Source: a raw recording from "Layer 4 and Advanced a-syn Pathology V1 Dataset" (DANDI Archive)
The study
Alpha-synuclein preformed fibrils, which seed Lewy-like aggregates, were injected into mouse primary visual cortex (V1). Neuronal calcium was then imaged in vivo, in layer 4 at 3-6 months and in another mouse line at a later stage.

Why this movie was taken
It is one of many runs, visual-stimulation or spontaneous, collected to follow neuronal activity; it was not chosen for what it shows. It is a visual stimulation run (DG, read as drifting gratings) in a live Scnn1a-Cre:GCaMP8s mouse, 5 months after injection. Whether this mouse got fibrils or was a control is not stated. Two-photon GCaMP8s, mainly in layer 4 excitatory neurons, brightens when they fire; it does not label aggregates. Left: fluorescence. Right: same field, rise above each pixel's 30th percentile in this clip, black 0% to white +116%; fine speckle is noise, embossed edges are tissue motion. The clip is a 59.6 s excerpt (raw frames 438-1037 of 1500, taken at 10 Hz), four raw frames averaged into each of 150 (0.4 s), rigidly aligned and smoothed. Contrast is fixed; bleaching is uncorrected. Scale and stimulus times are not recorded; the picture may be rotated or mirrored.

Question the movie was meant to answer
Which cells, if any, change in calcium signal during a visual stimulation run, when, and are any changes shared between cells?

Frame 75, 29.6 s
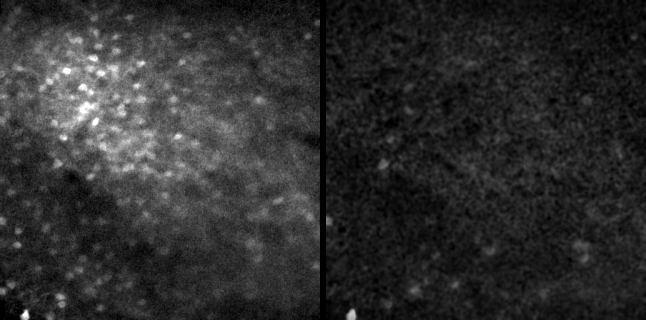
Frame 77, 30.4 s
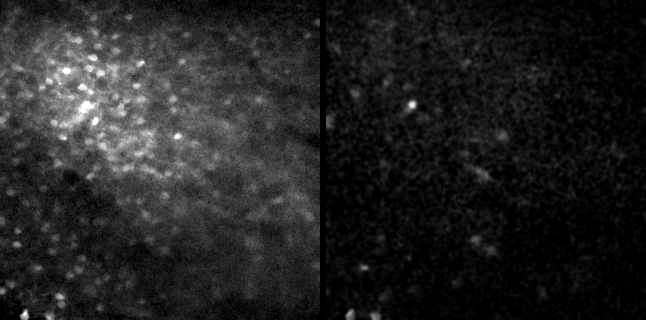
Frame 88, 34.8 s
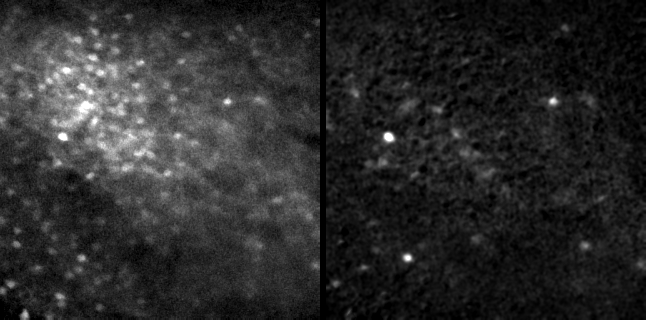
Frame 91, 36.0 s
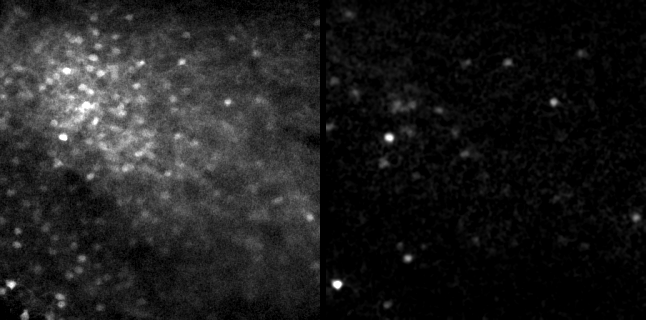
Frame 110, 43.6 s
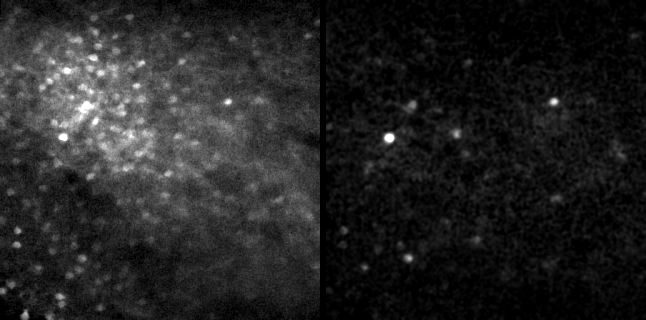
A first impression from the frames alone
A widely separated four-neuron set is active together twice, about 10 s apart. Seen: these somata overlap at about 33-36 s and are raised together again at 43.6 s, having all climbed within about a second from 42.4 s; the first overlap includes frames with almost no haze. Established: V1 cells with similar tuning are preferentially co-driven and interconnected. Inference: a repeated grating orientation or a recurring spontaneous ensemble could explain this. Unequal pulses and endings, and picking the set after seeing it, limit confidence.

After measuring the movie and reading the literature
Same scattered visual neurons active together twice
In one minute of a visual run, four scattered mouse visual-cortex neurons (part of a group of about eight of 67 active ones) brightened together twice about ten seconds apart, but whether this is a specific group or just a shared busy period cannot be settled from two events.

Limits first. Stimulus alignment, tuning, behaviour, the full 150 s recording and the same cells in a spontaneous run could not be tested. Surrogates that keep the slow busy period came out mixed.

Four of four named neurons, scattered over the field, do brighten together in two epochs. After removing surrounding haze, the border, lone, sparse-group and in-cluster cells rise by 34-90% at 33-36 s, dip around 40-42 s and rise to 43-89% at 43-45 s. The signal sits in the somata, barely depends on the haze correction, and residual motion is at most half a pixel. Averaging, alignment and display scaling would not make separate somata pulse. The excerpt, however, hides how often these cells fire apart. The observation stands.

Two details change its meaning. The border and lone cells stay about a third above baseline between the epochs and are elevated for 20-25 s overall; for them the second activation is recovery from a dip. Only the sparse-group and in-cluster cells fall to baseline and return. And the four are not a closed set: 8 of 67 active ROIs are raised in both epochs where 2 are expected, in windows chosen after the fact.

Is it more than chance? Letting surrogates search all window pairs, this pair is the strongest recurrence, with 5 of 44 ROIs and none of 100 whole-clip surrogates as high. It survives jitter of 3-12 s (p 0.025 or less). Other tests go against a specific group. The named four reach two joint epochs by chance 18% of the time within the busy half-minute and 21-40% under jitter. Without the two long-active cells p is 0.12, and the overlap maximised over windows gives p 0.22 under jitter. The tests disagree, and two events cannot settle it.

The cause is untested. A repeated grating would predict stimulus-locked onsets; the second half-rises are spread over about a second in a changed order, and no clear stimulus cycle appears. Neither is decisive. Excess co-activity appears in 5 of 5 other movies, spontaneous ones included, but a comparable double event in only 1 of 5. The same-mouse runs could not be matched cell by cell.

The nearest opened paper shows recurring ensembles in mouse V1 layer 2/3 with and without gratings (PMC8376248); only the layer and the fibril-study setting differ here, and this mouse's treatment is unknown. I found no paper for the dataset. This is a real coactivation, most likely ordinary shared V1 activity.

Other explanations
1. Repeated grating orientation, sub-case of the best explanation, about 25%. For: stimulus run, two onsets about 10 s apart. Against: no stimulus times; second half-rises spread over about 1.1 s with changed order; A and B up for 20-25 s, longer than a usual grating presentation (inference); no clear shared period, autocorrelation peaks at most 0.28.
2. Intrinsic ensemble or brain-state fluctuation, sub-case, about 45%. For: long uneven plateaux; runs of 12 s or more also occur in both spontaneous clips (2 and 16 cells). Against: no behaviour record; 2 events.
3. Chance overlap of long active periods, picked after seeing, about 27%. For: p 0.18 within the busy period; p 0.21-0.40 under jitter, 0.12 without A and B, 0.22 for overlap under jitter. Against: the window-pair test holds under all shifts.
4. Motion, focus, haze or processing artefact, under 3%. Against: checks. Averaging four frames limits timing to 0.4 s and alignment, smoothing and display scaling act on all pixels alike, so they would not create pulses confined to four separate somata; I re-measured from the left panel, not the ratio panel. Excerpting matters differently: 60 of 150 s hides how often the four fire apart.
5. Fibril-driven hypersynchrony: untestable, injection status not given; no probability above 3% is justified.

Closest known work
Nearest: PMC8376248 (passages read). Two-photon imaging of mouse V1 layer 2/3; recurring coactive ensembles in spontaneous and grating-evoked activity, tested with circular-shift surrogates. Same: cells co-activating repeatedly, same kind of test. Differs: layer 2/3, far longer recordings, known stimuli, no fibrils. Left as new: only the setting (mainly layer 4 cells, fibril-study mouse of unknown treatment), with 2 events.
PMC8643497 (passages read): fibril-seeded mice, S1 layer 2/3; pairwise correlation raised during whisking, not when stationary. Differs: S1, striatal injection, controls known.
PMC4974656 (passages read): mouse V1 tuning similarity falls with distance (length constant about 38 um) but is diverse locally; leaves scattered co-tuned cells possible. Our scale is unknown.
PMC11289260 (passages read): V1 responses more sustained in locomotion; a possible state effect, not shown here.
PMC11015011, PMC4338011, PMC5955581, PMC6971207 (abstract openings only): V1 ensemble, triplet and layer 4 imaging; not opened.

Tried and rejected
- Motion, focus, haze and duplicated frames as cause: rejected.
- A cell at (83,105) as the in-cluster member: its trace does not pulse at either time.
- Finding the four in the same-mouse runs: somata not matched.
- Stimulus cycle from population periodicity: no clear period.
- Preserved firing order: not there.
- A discrete quartet: about eight of 67 ROIs share both epochs.
- A strong claim of a specific group: weakened by jitter surrogates and by leaving out A and B.

